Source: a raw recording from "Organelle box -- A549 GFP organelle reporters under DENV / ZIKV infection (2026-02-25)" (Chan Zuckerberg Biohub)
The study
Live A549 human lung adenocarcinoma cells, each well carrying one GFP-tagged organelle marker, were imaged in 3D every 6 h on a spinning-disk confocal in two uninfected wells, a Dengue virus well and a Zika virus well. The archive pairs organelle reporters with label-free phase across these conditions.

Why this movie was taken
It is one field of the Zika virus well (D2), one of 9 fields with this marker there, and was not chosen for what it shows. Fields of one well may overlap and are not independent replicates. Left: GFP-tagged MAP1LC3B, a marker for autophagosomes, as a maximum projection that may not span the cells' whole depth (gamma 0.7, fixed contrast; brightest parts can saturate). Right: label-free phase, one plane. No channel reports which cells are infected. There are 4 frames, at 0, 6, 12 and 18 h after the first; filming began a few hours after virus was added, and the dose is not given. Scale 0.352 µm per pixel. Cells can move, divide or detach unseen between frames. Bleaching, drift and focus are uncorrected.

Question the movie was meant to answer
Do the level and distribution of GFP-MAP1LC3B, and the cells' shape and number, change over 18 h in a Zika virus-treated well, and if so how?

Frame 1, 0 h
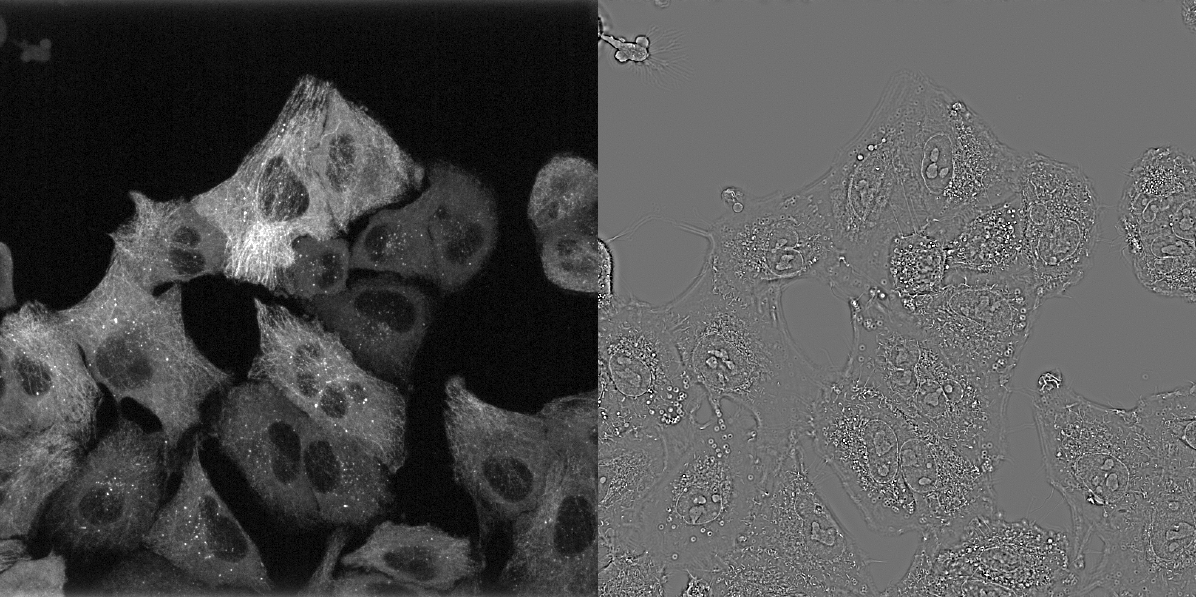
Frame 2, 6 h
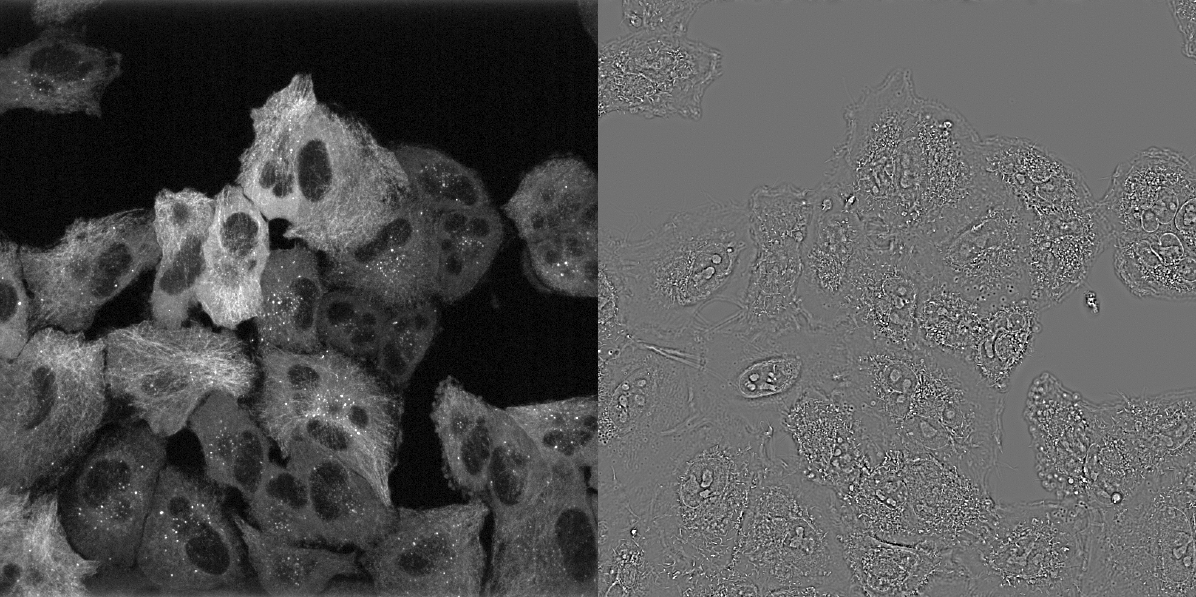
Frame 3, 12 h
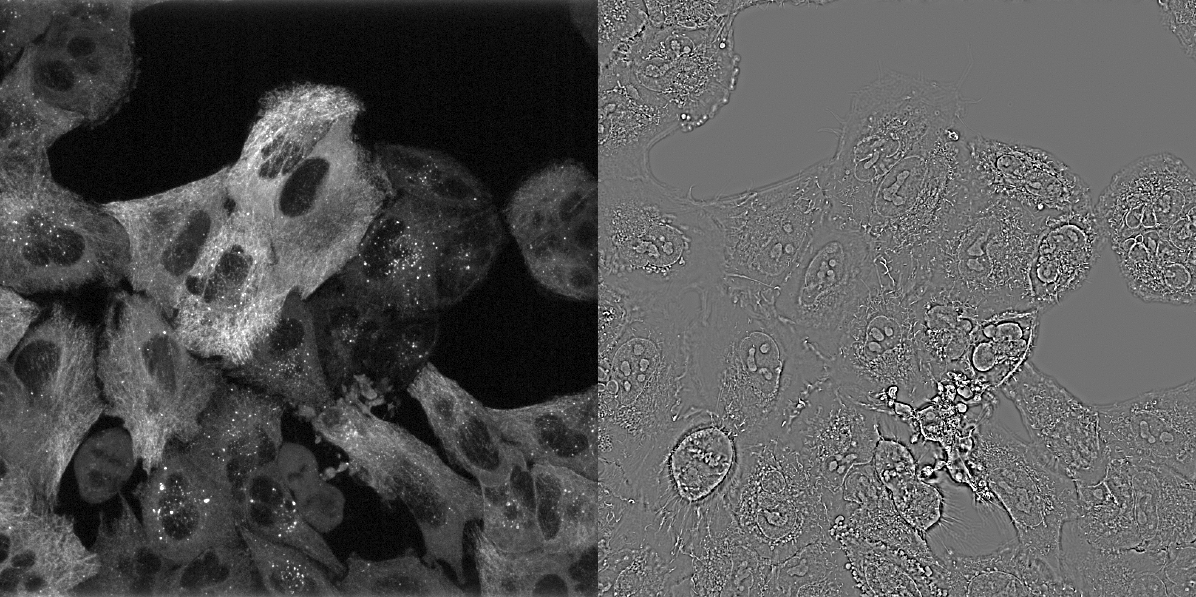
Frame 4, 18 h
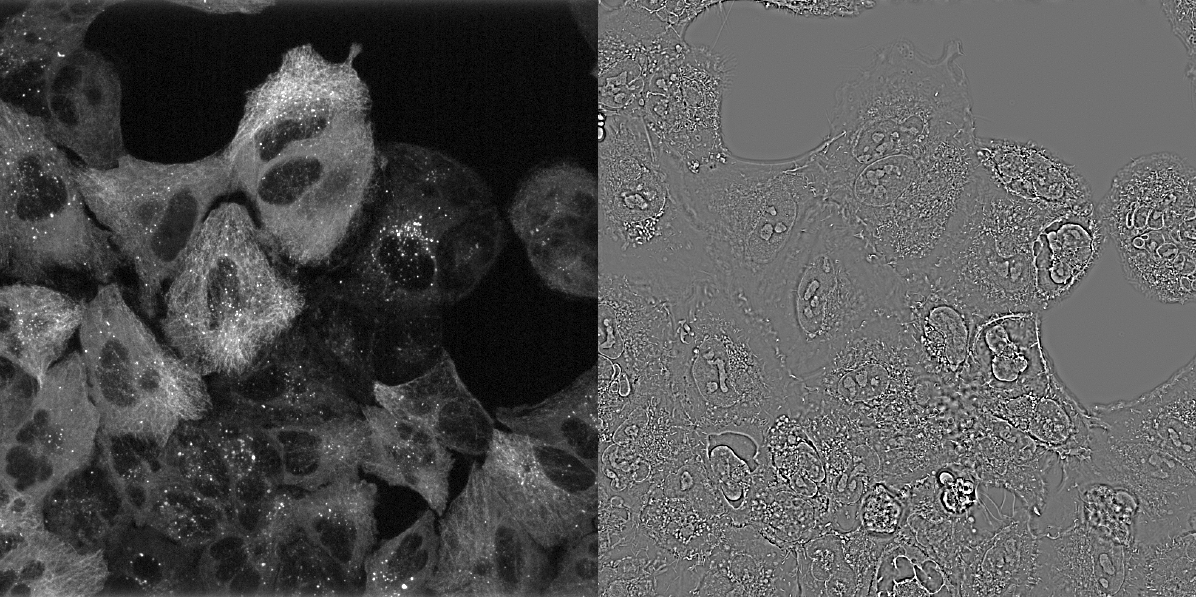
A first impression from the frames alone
One edge cell gathers LC3B puncta into a juxtanuclear cap and ring while its diffuse LC3B falls. The frames show puncta beside this nucleus early on. They brighten at 12 h and form a tight cap and ring by 18 h, while diffuse LC3B falls to about half; the bright neighbours keep their diffuse pool. Lipidation draws on soluble LC3B-I, and dynein moves autophagosomes toward the centrosome. My inference is that this cell shifts LC3B onto membrane and collects it where lysosomes gather, without clearing it fully. Zika replication membranes also gather beside the nucleus in other work, so the cap may mark autophagosomes crowding around or held out of a virus factory. Slow degradation in a stressed or dying cell is an alternative.

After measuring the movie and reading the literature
LC3 spots gather near nucleus; controls do too
In one lung cell from a Zika-treated well, spots of an autophagy marker beside the nucleus became brighter and more numerous while the background signal faded; similar clusters exist in uninfected wells, and two neighbouring cells lost background signal without gaining spots, so neither a viral cause nor a transfer from background to spots is shown.

Untested first: no antigen, lysosome or centrosome marker, flux block or z-stack is available, so cause and mechanism cannot be tested here.

What is seen is one cell. A flat, dim cell at the free edge of a Zika-treated A549 island raises its punctate GFP-LC3 from 2-3% of projected light at 0-6 h to 11% at 12 h and 21% at 18 h, while diffuse cytoplasm falls from 151 to 67 between 6 and 18 h. The rise does not depend on threshold. By 18 h, 90% of punctate light lies within 5 µm of the nucleus and fills an indentation in it. The group was juxtanuclear from the start and its overall spread did not shrink, so it brightens and presses against the nucleus rather than converging.

Conversion of diffuse to membrane LC3 is not shown. Two of two neighbouring edge cells lose diffuse LC3 more strongly (82 to 35, 88 to 26) while their puncta weaken, and in the capped cell the gain is about a third of the loss. A maximum projection cannot give a balance: flattening alone could lower diffuse signal and reveal some puncta.

The virus-factory reading has no direct support. Dense puncta clusters occur in 3 of 3 uninfected fields. Uninfected cells carry caps from 0 h, one beside an indented nucleus at 18 h, and uninfected windows reach 31-32% punctate light. In three tracked uninfected cells or groups the punctate share rose in all, with diffuse loss in two. The likeliest account (inference) is accumulation in the usual juxtanuclear zone where late autophagosomes travel (PMC4906411, abstract).

Results that go against this ordinary reading concern amount. The target's punctate light rose 7.5-fold, against 1.1- to 1.7-fold in the tracked controls, which were chosen for already having caps. At 18 h there are 42 dense clusters in three Zika fields and 25 in three uninfected fields; at 0 h, 9 and 17. Median punctate share and spot density rise in 3 of 3 Zika fields and 0 of 3 uninfected fields, though the upper tail rises in two of three uninfected fields. A Zika effect on LC3 spot number is therefore a lead, but it rests on one well whose fields may overlap. It would match the nearest paper opened, PMC5977252, where Zika raises LC3-II and LC3 dots in HUVEC; Junín virus does similarly in A549 (PMC6583977). What is left as new is a single-cell time course without infection readout. No source paper exists in the record or was found. Score: low.

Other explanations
1) Diffuse LC3 converted to membrane LC3 in this cell: about 30% as a material contributor. For: simultaneous fall and rise in 1 cell. Against: gain is about a third of the loss, and 2 of 2 neighbours lose diffuse signal with no gain; this does not exclude conversion in the capped cell. 2) Zika raises autophagosome number: about 40%, compatible with the main account. For: 0 to 18 h, Zika fields (3 of 3) rise and uninfected (0 of 3) do not in median punctate share (2.2 to 3.1, 1.8 to 3.6, 3.2 to 5.9 against 3.3 to 1.8, 2.9 to 2.3, 2.0 to 1.6%) and in spots per 1000 µm² (17.8 to 23.6, 16.7 to 24.3, 18.2 to 30.0 against 23.3 to 17.1, 21.7 to 19.2, 23.3 to 22.9). Against: one Zika well, no infection readout, Zika fields start lower, changes are not monotonic, 95th percentiles rise in 2 of 3 uninfected fields (7.2 to 9.4, 12.1 to 17.3%), and two of the highest shares (31.0, 32.1%) are in an uninfected field. 3) Cap crowds around or is held out of a virus factory: about 5-8%. Against: puncta fill the indentation; controls show the same. No antigen, so not excluded. 4) Slowed turnover or stress: about 25%; neighbours round up in phase, this cell stays flat. 5) Imaging: flattening can bring puncta into the projected depth and lower diffuse signal, and bleaching or focus can lower it (field medians 161 to 145 in main, 198 to 161 in control U1_4). Likely part of the diffuse loss; unlikely to explain most of the punctate gain after 6 h, when the cell is already spread (749 to 973 µm²).

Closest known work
PMC5977252 (opened, passages), nearest: Zika in HUVEC raises LC3-II from 18 h and the share of cells with fluorescent LC3 dots at 24 h, with dispersed LC3 in mock cells. Same: virus, diffuse-to-dots change, timing. Differs: HUVEC, no tracking of one cell, no cap in the passages read. Left as new: only a one-cell time course in A549 with no infection readout. PMC6583977 (opened, passages): Junín virus in A549 shifts RFP-LC3 from diffuse to punctate; same cell line, other virus. PMC10754076 (opened, passages): flavivirus ER gathers in perinuclear replication compartments; same place, no LC3 passage returned. PMC4906411 (abstract only): late autophagosomes move to the perinuclear region by Rab7-RILP-dynein. PMC5915449 (abstract only): perinuclear Zika factory in Vero cells.

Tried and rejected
A cap detector with a compactness cut of 0.6 gave 51 caps in Zika and 31 in uninfected fields, but it missed the target at 12 and 18 h (0.58, 0.51), so that count is not used. Its looser 'dense cluster' count (at least 10 spots within 6 µm) finds the target at all four times and is used; it counts clusters, not verified cells, and the same cell recurs across frames. Neighbour probes in a check and the 18 h bright-cell probe in a check fell off the cells and are not used. Some top windows in a check are bright-cell borders (U1_4 f4 at 387,256; Z8 f1 at 526,356). The U2_0 track in a check follows a cell group, not one cell. My first draft said the factory and conversion readings were 'not supported' and that the refutation was largely met; the cluster count narrows this to 'cannot tell', because caps exist in controls but are not shown to be equally frequent.

